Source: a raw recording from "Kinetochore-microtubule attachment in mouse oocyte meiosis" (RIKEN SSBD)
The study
The authors ask how the stability of kinetochore-microtubule attachments is regulated in space and time during meiosis I in mouse oocytes, including the part played by Aurora B and C kinases.

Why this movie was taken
It is one raw recording of a set collected to follow kinetochores and chromosomes in live oocytes, and was not chosen for what it shows. The archive says AZD1152, an Aurora B/C inhibitor, was added 3 h after nuclear envelope breakdown. The frame of addition is not recorded, and the set may include untreated controls, so treatment of this oocyte is not certain, although the file name contains "AZD". It is one of two recordings in the session, probably consecutive parts. Left: confocal fluorescence, maximum projection of 17 planes 1.5 µm apart; green is mEGFP-CENP-C (kinetochores), magenta is H2B-mCherry (chromosomes). Right: transmitted light, middle plane only. Field 30 µm, 0.119 µm per pixel. 150 frames, about 5.14 min apart, 0 to 766.5 min; stage at the first frame unrecorded. Seven frames are missing and black. Whole-field jumps are probably re-centring. Images are smoothed with fixed contrast; bleaching is uncorrected. Projection hides depth, and microtubules are not labelled.

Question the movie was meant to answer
How do the positions and arrangement of kinetochores and chromosomes change over time in an oocyte from the AZD1152 set?

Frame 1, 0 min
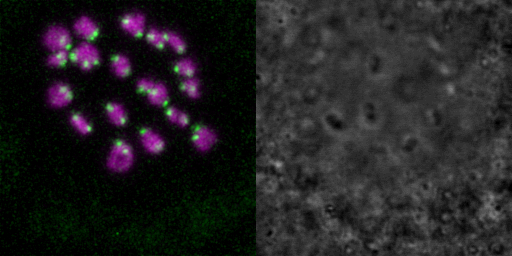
This is a mouse oocyte in meiosis I, whose 20 bivalents, each a pair of homologues joined by crossovers and sister cohesion, must be sorted without centrioles. Each homologue's two sister kinetochores normally act as a unit. From other work, microtubules organise around the chromosomes into a bipolar spindle, the bivalents congress and stretch, and one homologue goes to each pole at anaphase. Aurora B/C destabilises incorrect kinetochore-microtubule attachments; stable ones build up only over hours. AZD1152 tests what happens when that correction is weakened, although whether this oocyte received it, and when, is uncertain.

The oocyte is probably in prometaphase. Its compact, individually resolved chromosomes are dispersed over about 20 µm, some around the edge and others inside, with no plate. Several elongated bivalents carry CENP-C at both ends, as expected for homologous kinetochores facing apart, and most of these lie within about 30° of one diagonal, so opposing pulls may already share an axis. Rounder ones are probably seen end-on or overlap in projection. In transmitted light the chromosomes lie in a smooth area bordered by granular cytoplasm, with no nuclear envelope or nucleolus. In sibling oocytes of this set, chromatin is still tangled when the nucleus opens and resolves into compact bivalents more than half an hour later, so breakdown is probably at least that far back.

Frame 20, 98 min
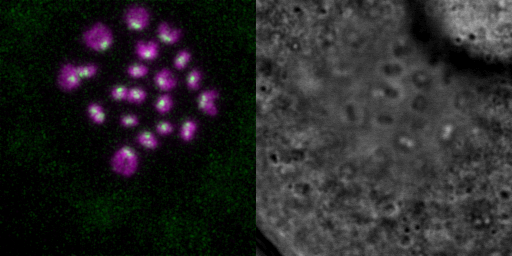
The oocyte is still holding its homologues together, and its bivalents probably share a bipolar spindle that tilts toward the viewing axis. For the first hour or so many were elongated, with CENP-C at opposite ends and axes roughly parallel, as expected when homologous kinetochores are pulled toward opposite poles. Now 20 bodies can be counted, so anaphase has not occurred. Nearly all look short and round, with paired CENP-C spots close together or overlapping, and together they form a broad disc.

The simplest reading is a metaphase-like plate seen nearly end-on, with the separation of homologous kinetochores hidden in depth. Lost tension, for instance from detached microtubules, could also bring them together, and projection cannot exclude it. The largest outer bivalents point their kinetochores inward and their arms outward, perhaps because the spindle pushes arms out.

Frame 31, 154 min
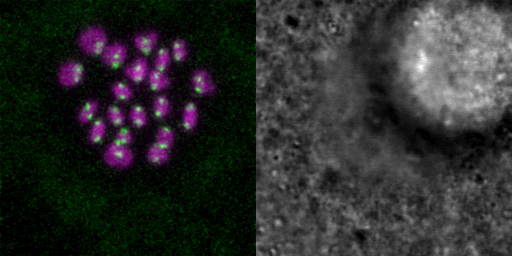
The spindle is probably turning as a unit, bringing the bivalents' stretched axes back into view. From about 108 to 123 min most CENP-C pairs still lay close together, many side by side; after 134 min they shifted together toward one shared axis, and by 154 min many bivalents are elongated along it, with kinetochores clearly apart. So many bivalents changing direction together fits a tilting bipolar array better than separate re-orientations, and it makes lost tension less likely as the reason for the earlier short shapes. Some real stretching could add to this, which projection cannot separate.

Twenty bodies are still countable, so cohesion holds and anaphase has not begun. The large outer bivalents mostly keep their kinetochores inward and arms outward.

In transmitted light, a rounded, bright-centred body with a dark rim comes several micrometres closer to the chromosomes. A sibling oocyte shows a similar body beside and then across its still-forming chromosomes around nuclear breakdown, so it is probably an out-of-focus inclusion such as a vacuole or droplet, not a product of this spindle or a polar body. The spindle may be drifting toward it as much as the reverse. No effect of AZD1152 can be inferred yet.

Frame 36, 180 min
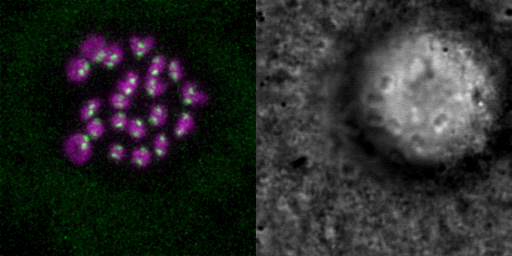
The spindle axis has probably swung back toward the viewing direction, so the array appears to be rocking rather than turning steadily. Stretching in the plane peaks near 159 min, when many CENP-C pairs are well separated along one axis. By 165 to 175 min most bivalents look shorter, their pairs closer and less uniformly oriented, and they spread into a loose, disc-like arrangement. A few lengthen again by 180 min. Such coordinated change fits tilting better than individual attachment loss, but a partial, temporary fall in tension remains possible.

Twenty bodies remain countable, so homologues have not separated. The large bivalent at the lower edge shifts several micrometres around the rim, yet keeps its CENP-C inward and arms outward, perhaps because the spindle keeps pushing its bulky arms out.

The rounded structure now overlaps much of the chromosome region in transmitted light without displacing bivalents. It probably lies above or below them, so its apparent advance need not be entry into the spindle.

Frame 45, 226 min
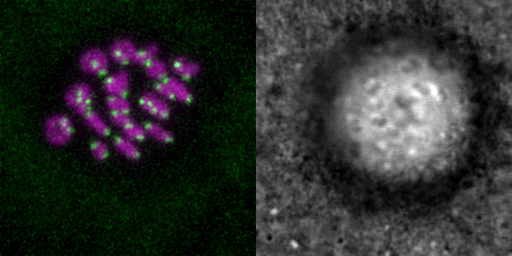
The spindle axis is probably tilting back toward the image plane while its direction of tilt swings round. By 195 min the bivalents still look short and varied in direction; from 206 to 216 min their CENP-C pairs spread along one shared axis, and by 226 min they are longer and that axis has turned by roughly another 40°. The large peripheral bivalents keep nearly the same places meanwhile, so the array is not simply spinning in the plane. Near-end-on, a small tilt can redirect the projected axis greatly. This resembles wobbling more than back-and-forth rocking, although real stretching may contribute.

No separation into two homologue sets is visible, though overlap now prevents a sure count. One large bivalent stays at the rim, its CENP-C pair close together and facing inward.

The rounded body in transmitted light now overlaps most of the array. Dark shapes inside it resemble the bivalents, and at 216 min they are elongated along the chromosome axis, as expected if the bivalents are seen through an object at another depth. It does not mark the spindle's outline, because several rim bivalents lie beyond its bright centre.

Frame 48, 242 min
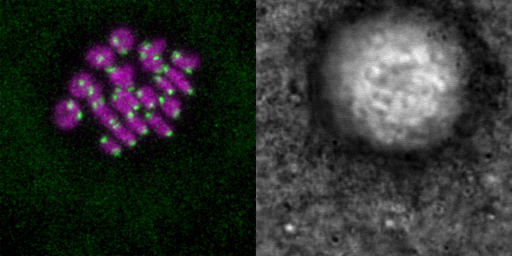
The bipolar array is probably holding its orientation now, with the tilting slowed or paused. Since 226 min most inner bivalents have kept their CENP-C pairs along nearly the same axis, which turns by only about 10° at most. They stay elongated, as expected if opposing pulls still stretch homologues that remain joined.

The bivalents also look more closely packed. A gap in the interior closes by 237 min, and the large rim bivalent moves a micrometre or two toward its neighbours. A slight tilt that makes them overlap in projection could explain this as well as true gathering at the equator.

The rim bivalent's two kinetochores lie inward, along the common axis, while its arms bulge outward. That fits attachment to both poles with displaced arms better than a detached chromosome, though microtubules are unseen.

No two homologue sets are moving apart, so anaphase has not visibly begun. Stable alignment alone cannot reveal whether Aurora B/C is inhibited.

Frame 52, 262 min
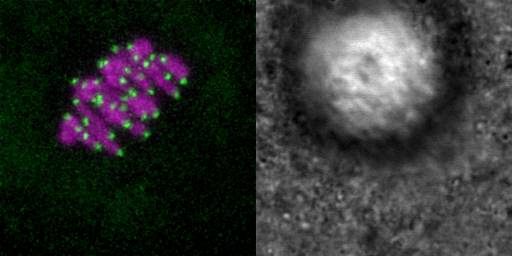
The bipolar array has probably tilted further toward the image plane, showing its metaphase-like plate more nearly from the side. The chromosome mass thins along the shared bivalent axis from roughly 13 to 10-11 µm, while its length across that axis stays near 17 µm. A disc turning edge-on would do this, although some bivalents may also be moving closer to the equator. The change is slight until 252 min, then faster, so the pause I proposed at 242 min was brief.

The rounded bivalents along one face support tilting: their CENP-C spots, earlier set over or inside the chromatin, now appear at the outer, pole-facing edge, while others mark the opposite edge. The rim bivalent draws closer but keeps its arms pointing outward.

Kinetochores facing both sides fit widespread bipolar attachment under tension. Chromatin still spans the middle, with no two sets moving apart, so anaphase is not evident, though overlap prevents a count. An effect of AZD1152 remains undetermined.

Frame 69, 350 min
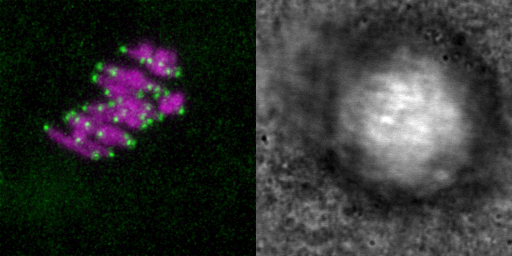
The spindle first presents its most ordered metaphase-like plate, then some bivalents lose alignment. By 293 min the plate is almost edge-on and about 7 µm thick, with CENP-C lining both faces, which supports the tilt inferred at 262 min and widespread bi-orientation.

From 309 min a notch opens in the plate. By 319 min one rounded bivalent lies about 5 µm off the midline toward one pole, while others at both ends protrude the opposite way. Renewed tilt may contribute, but it does not easily explain this isolated body while CENP-C still lines both faces. Unequal pulling or faulty attachments probably let individual bivalents slip. By 350 min a rounded bivalent lies against the plate, possibly the same one returning.

Most bivalents remain stretched, along an axis turned roughly 20° since 262 min, and no two homologue sets separate. Misalignment can follow Aurora B/C inhibition, but untreated oocytes can also show it, so this does not establish treatment.

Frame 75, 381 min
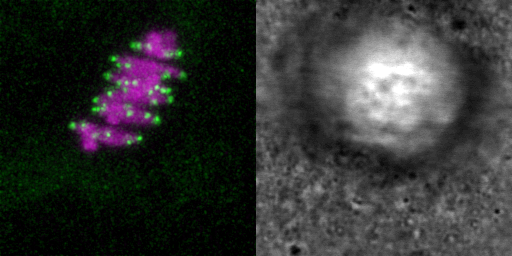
The oocyte is drawing its misaligned bivalents back toward a common plate while the array turns. At 355 min the rounded bivalent still juts about as far out on one face, but by 360 min it lies flush with its neighbours, and apart from a bulge at 370 min, which may be the same body, it stays close. A stretched bivalent at the opposite end also pulls in, and the plate narrows along the bivalent axis from about 11 to 8 µm. Its kinetochores probably kept or regained links to both poles, so balanced pulling could recentre them; some tilting could add to the narrowing.

The bivalent axes and the plate's long axis turn by roughly 15° in the same direction, which fits rotation of the whole array rather than separate shifts. The plate remains slanted, its ends staggered toward opposite poles.

CENP-C still lines both faces with chromatin between, so homologues appear joined and anaphase has not begun. Recovery shows these slips were reversible, but not whether Aurora B/C activity corrected them.

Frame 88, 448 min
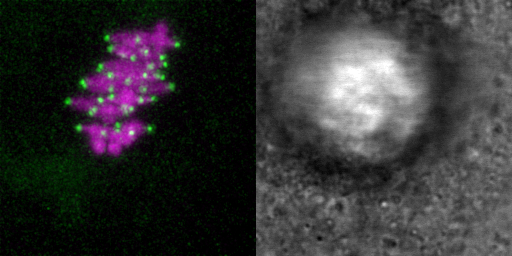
The oocyte still holds its homologues together, but the recentring seen at 381 min was temporary: at least one bivalent is now pulled strongly off balance. From 391 to 427 min a thin bivalent near one end of the plate extends about 5 µm beyond one face, led by CENP-C. Chromatin trails back into the plate, so kinetochore microtubules probably drag one homologue poleward while the other stays anchored. Tilt alone would not single out one bivalent while most neighbours kept an ordered edge for over half an hour.

By 437 min that extension is gone, either recoiled or re-oriented, and the plate broadens to about 10 µm. CENP-C now spreads through its interior as well as along both faces, and other tapered bivalents protrude. Renewed tilt probably contributes, as could several bivalents slipping unequally.

The bivalents at one rim keep their arms outward. No two homologue sets part and no polar body appears, so anaphase has not begun. Weak error correction could sustain such unequal pulling, but treatment remains unproven.

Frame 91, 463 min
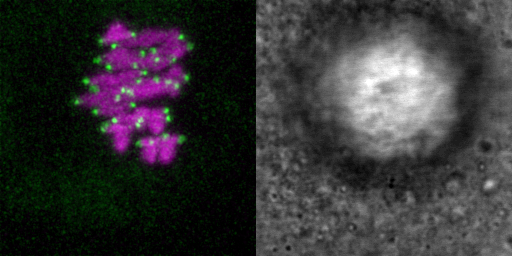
The oocyte keeps its bivalents joined, but their arrangement shears: the end of the array that leaned toward one pole at 448 min leans toward the other by 463 min, while most bivalent axes turn little. Rotation of the whole array in the image plane would turn both together. The spindle may instead be rolling about its own long axis, revealing a different side of an uneven plate, or individual bivalents may be sliding along it; projection cannot separate these.

The clearest local change is at the rim with the outward-facing arms. A gap opens there from 453 min, and one body moves about 3 µm poleward relative to the plate, almost detaching by 463 min. It shows two arm lobes with CENP-C on both flanks, so it is probably an intact bivalent pulled off balance rather than a separated homologue.

CENP-C remains scattered through the chromatin, and no two sets part. Alignment is still incomplete, but anaphase is not evident, and treatment stays unproven.

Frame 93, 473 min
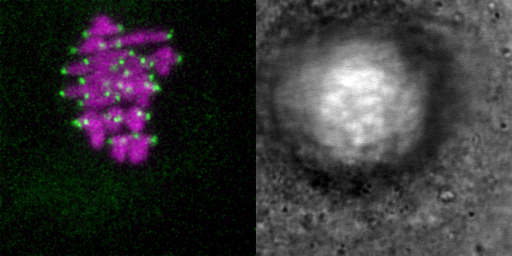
The bivalents keep shifting individually while the array holds its orientation, and which one sits off balance changes. The rim bivalent that had nearly detached at 463 min moves about 1-1.5 µm back beneath its neighbours, CENP-C still on both flanks. That supports an intact, still-attached bivalent whose opposing pulls can recentre it.

Near the opposite end, two overlapping bivalents come apart, mostly after 468 min. One stays thin and stretched along the spindle axis with CENP-C at its tip, while a rounded body beside it now stands out from the plate, CENP-C on its outer edge. This body may also have CENP-C on its inner side, so unequal pulling on a joined pair is likelier than a freed homologue.

The common bivalent axis and the plate's long axis each turn by only a couple of degrees, so rotation in the image plane does not explain these displacements. Rolling or tilting could still uncover the rounded body.

Chromatin still spans the middle and no two homologue sets part. Anaphase is not evident, and alignment remains unstable.

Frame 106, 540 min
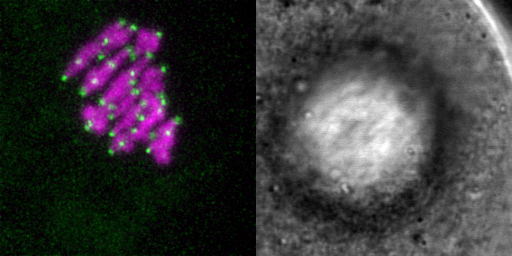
The oocyte is turning its whole bipolar array: bivalent axes rotate by about 35-40° in one direction, and coarse striations over the chromosomes in transmitted light turn the same way by at least half as much. Homologues remain joined, because elongated bivalents still span the middle and no two sets part.

Positions along the spindle remain unstable. The thin bivalent keeps its CENP-C tip well poleward until 494 min, then the tip lies flush by 504 min, when both faces look most even. That fits recentring by opposing pulls, though tilt could shorten its profile. By 540 min the faces are uneven again, with rounded bodies set toward both poles, and the plate's long axis has turned only about half as far as the bivalents. Individual slipping or rolling probably adds to the rotation. The rim bivalent stands apart, CENP-C on both flanks and arms outward.

A curved border, probably the oocyte's edge, comes into view from about 490 min. The centre of the chromosomes lies about 17 µm from it then and about 15 µm by 540 min, with the spindle axis pointing roughly toward it. Slow migration toward the cortex is possible, but a focus shift or rolling of the oocyte could contribute. Treatment remains unproven.

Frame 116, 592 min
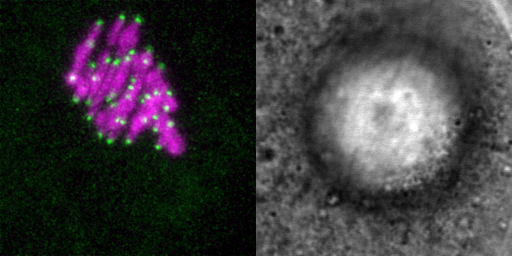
The oocyte is still in a metaphase-like state. The bipolar array keeps turning, mostly before 566 min, and most bivalent axes swing a further 15-20° together. Striations in the spindle region turn the same way, supporting whole-spindle rotation.

Within it, alignment improves and then slips. A rounded bivalent set toward one pole stands apart until 556 min, but its gap closes by 566 min and it blends into that face by 576 min, probably recentred by opposing pulls, although rolling could hide it. The opposite face then becomes staggered: at 592 min several stretched bivalents project poleward, CENP-C at their tips, while the rim bivalent extends the other way, arms outward.

The chromosomes have not approached the oocyte's edge, and the spindle axis now points less directly at it, so the migration I suggested at 540 min is not supported.

No homologue sets part after nearly 10 h of recording. Untreated oocytes often reach anaphase by about then, so a delay is possible, but drug, checkpoint signalling and imaging stress cannot be separated.

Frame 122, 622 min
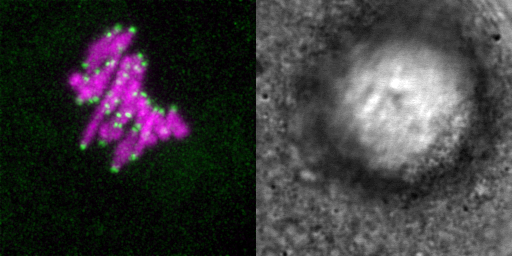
The bipolar array is becoming more staggered, with bivalents at its two ends set toward opposite poles. At the end already shifted at 592 min, two or three thin bivalents stay poleward. Around 602 min one shows CENP-C at both ends, about 8 µm apart, so whole, joined bivalents are probably displaced rather than freed homologues. By 622 min they overlap, and a partial gap sets their cluster apart. Near the other end, stretched bivalents extend 2-3 µm the opposite way, mostly from 602 to 612 min, CENP-C leading.

The rim bivalent goes against these neighbours. A gap isolates it by 602-607 min, then it shifts a micrometre or two toward the other pole and by 622 min rejoins them, arms still outward. Opposing pulls probably move bivalents individually, although rolling of an uneven plate could contribute.

Bivalent axes turn only slightly, so rotation has slowed. Chromatin still bridges the middle and no two homologue sets part: anaphase is not evident, and treatment remains unproven.

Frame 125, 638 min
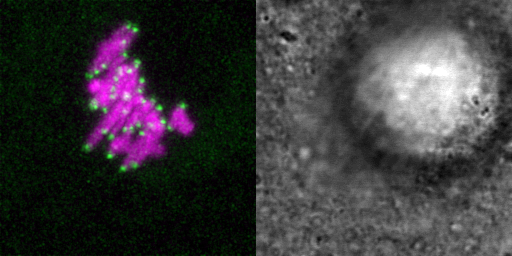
The oocyte keeps its bivalents joined and is partly regathering the plate, but the rim bivalent slips off again. The partial gap beside the poleward cluster at one end persists to 628 min, when one elongated bivalent there carries CENP-C at both ends, then largely closes by 633-638 min. That cluster's leading CENP-C stays well poleward, so the bivalents have packed together or overlap in projection rather than fully recentring. At the opposite end a thin, pointed profile becomes blunter, which fits slight rolling or tilt as well as altered pulling.

Only a narrow bridge holds the rim bivalent by 628-633 min, and by 638 min a clear gap of nearly a micrometre isolates it. CENP-C marks its poleward tip, and another spot lies at its inner edge, so it is probably an intact bivalent, though that second spot could belong to a neighbour.

Striations in the spindle region fade, probably because tilt or focus took the bivalents out of that plane. No two homologue sets part, so anaphase is not evident and treatment remains unproven.

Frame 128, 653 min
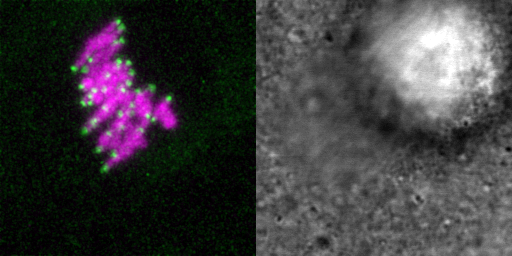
The bivalents remain under opposing pulls while the rim bivalent drifts back toward the plate. Its gap narrows from 643 min and is nearly closed by 653 min. Its poleward CENP-C and the inner spot stay about 3 µm apart throughout, roughly along the common axis, with arms still outward. That makes the inner spot more likely its own second kinetochore, and so favours an intact bivalent with links to both poles.

Elsewhere the stagger persists. The poleward cluster at one end keeps CENP-C on both sides, 7-8 µm apart, while a pointed, CENP-C-tipped profile reappears at the other end by 643 min. The blunting at 638 min was therefore brief, probably from slight rolling or changing pulls. Bivalent axes hardly turn.

In transmitted light, the rounded bright body moves about 3 µm relative to the chromosomes, roughly toward one pole, and no longer covers most of them. The bivalents do not follow it, so spindle and inclusion move independently.

No two homologue sets part; anaphase is not evident.

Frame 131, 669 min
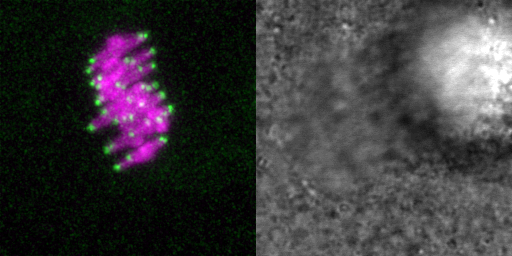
The oocyte is drawing its bivalents back toward a common plate, and its homologues stay joined. Most bivalent axes swing together by about 20-25°, mainly after 658 min, in the opposite direction to the long turn before 566 min. The plate's long axis turns only about 10° the same way, so the two lie closer to perpendicular and the stagger falls. Rigid rotation would turn both equally, so bivalents have probably also slid along the spindle under opposing pulls, or rolling now shows a more even side of the plate.

The rim bivalent rejoins its neighbours by 664 min, and at 669 min its CENP-C lies flush with one face. The cluster at one end also packs in, its slender outline rounder by 669 min. Recentring is incomplete, since several thin, CENP-C-tipped bivalents still project from the opposite face.

In transmitted light, the rounded bright body drifts another 3 µm or so poleward relative to the chromosomes, which now lie outside most of it, as expected of an inclusion separate from the spindle.

Chromatin still spans the middle, so anaphase is not evident. Treatment remains unproven.

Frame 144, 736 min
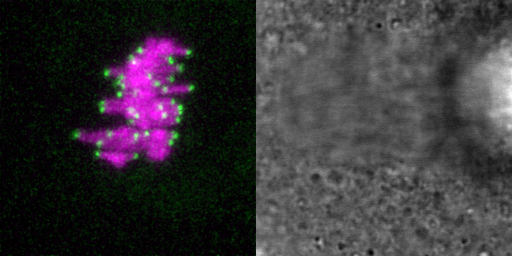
The oocyte keeps its homologues joined while the whole array turns, and the regathering at 669 min does not last. Bivalent axes and the plate's long axis both swing by roughly 20-30° in the same direction, continuing the reversed turn that began after 658 min and favouring rotation of the whole spindle. The turn is unsteady, with bivalent axes partly swinging back by 700 min before turning again.

Within it, the off-balance bivalents change. One CENP-C-tipped profile points to one pole from 679 to 700 min and is gone by 715 min; by 725-736 min a long, thin one near the rim extends several micrometres toward the other pole. Unequal pulling probably continues, with tilt contributing.

At the rim, a bivalent shows CENP-C on both sides, about 4.5 µm apart, with arms bulging outward from 715 min, good evidence for bi-orientation.

A granule-poor zone with faint striations along the bivalent axes surrounds the chromosomes and probably is the spindle region.

Anaphase is still absent after 12 h of recording, so delay or arrest is likely, but treatment remains unproven.

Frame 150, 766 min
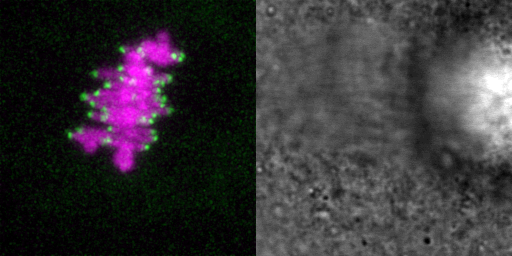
The oocyte ends the recording with its homologues still joined. The bivalents first come into their best order in this interval, then become staggered again. The gap isolating the rim cluster closes by 746 min, and the long bivalent still leads poleward at 751 min. By 756 min it is level with its neighbours, which lie like rungs with CENP-C lining both faces, about 10 µm apart. Balanced opposing pulls probably recentred it, though slight rolling could contribute.

By 766 min, bivalent axes and the plate's long axis have turned together by about 10°, favouring whole-array rotation, while a notch and displaced bivalents at both ends suggest local slipping too. One rim bivalent keeps CENP-C on both sides, about 4.4 µm apart, its arms outward.

Faint striations parallel to the bivalents again fit a spindle around them. Bi-orientation therefore looks widespread but positioning never settles, and neither anaphase nor polar body extrusion is seen in nearly 13 h. Weak Aurora B/C correction could contribute, but without confirmed treatment or a matched control, the cause stays open.

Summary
The oocyte's bivalents, homologues joined by cohesion and crossovers, behave as if pulled toward opposite poles of one bipolar spindle, though microtubules are unseen. At 0 min they are scattered but already partly aligned along one diagonal. Twenty bodies are countable at 98-180 min, their shared axis probably tilting in and out of view. By 242 min most inner bivalents lie parallel, and at 293 min they form the most compact plate, about 7 µm thick, with CENP-C lining both faces. From 309 min, individual bivalents repeatedly slip poleward and recentre: a rounded one at 319-360 min, a rim bivalent at 463-473 and 638-664 min, and staggered clusters around 622 min. Unequal pulling probably drives these slips, with tilt and rolling contributing. The array also turns, by about 110° one way from 262 to 566 min and then back by about 50° from 653 to 756 min. Order improves at 756 min but is staggered again at 766 min. Chromatin still joins the two sides, without visible anaphase or polar body extrusion.

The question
The movie answers it partly. Kinetochore pairs go from loosely sharing an axis (0 min) to a well-defined common axis (242 min), then to opposite faces of a plate (293 min). Bi-orientation therefore looks widespread, but alignment does not last: 319, 463 and 622 min show displaced bivalents, 756 min renewed order and 766 min stagger again. Homologues do not separate in nearly 13 h, so delay or arrest is likely. Oocytes with disrupted Aurora C also swing between nearly aligned and misaligned and mostly stop at metaphase I with bivalents (PMC3937256), so this behaviour is compatible with weakened Aurora activity. High AZD1152 is reported there to give misaligned univalents, which are not evident here. The movie cannot attribute anything to AZD1152, because treatment, its timing and the starting stage are uncertain and there is no matched control. Projection leaves true distances and attachment types unresolved.

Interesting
1. Stretch may increase. Kinetochores of elongated bivalents lie 2-3 µm apart at 0 min, but about 8 µm apart in one at 602 min. Stronger pulling or softer chromatin could explain this. Confidence is moderate, since early tilt shortens profiles and later overlap can mispair spots. Three-dimensional tracking of kinetochore pairs, then microtubule depolymerisation to test recoil, would help.

2. Rim bivalents keep kinetochores inward and arms outward, even while slipping (463, 653, 766 min). Spindle microtubules or chromokinesins may push bulky arms out. I am confident of the arrangement, not the cause. Label microtubules and deplete chromokinesins such as Kid.

3. The array turns for hours without settling at the cortex. The chromosomes' centre lies about 17 µm from the visible oocyte edge near 494 min and 15 µm at 545-576 min, then about 17 µm again at 592 min. Spindle migration may stall or reverse, or the oocyte may roll or imaging may affect it. Rotation and its reversal are fairly secure, but failed migration is not, because the edge is seen in one plane and only part of the time. Wider-field imaging of spindle poles and F-actin, with untreated and low-light controls, would test this.

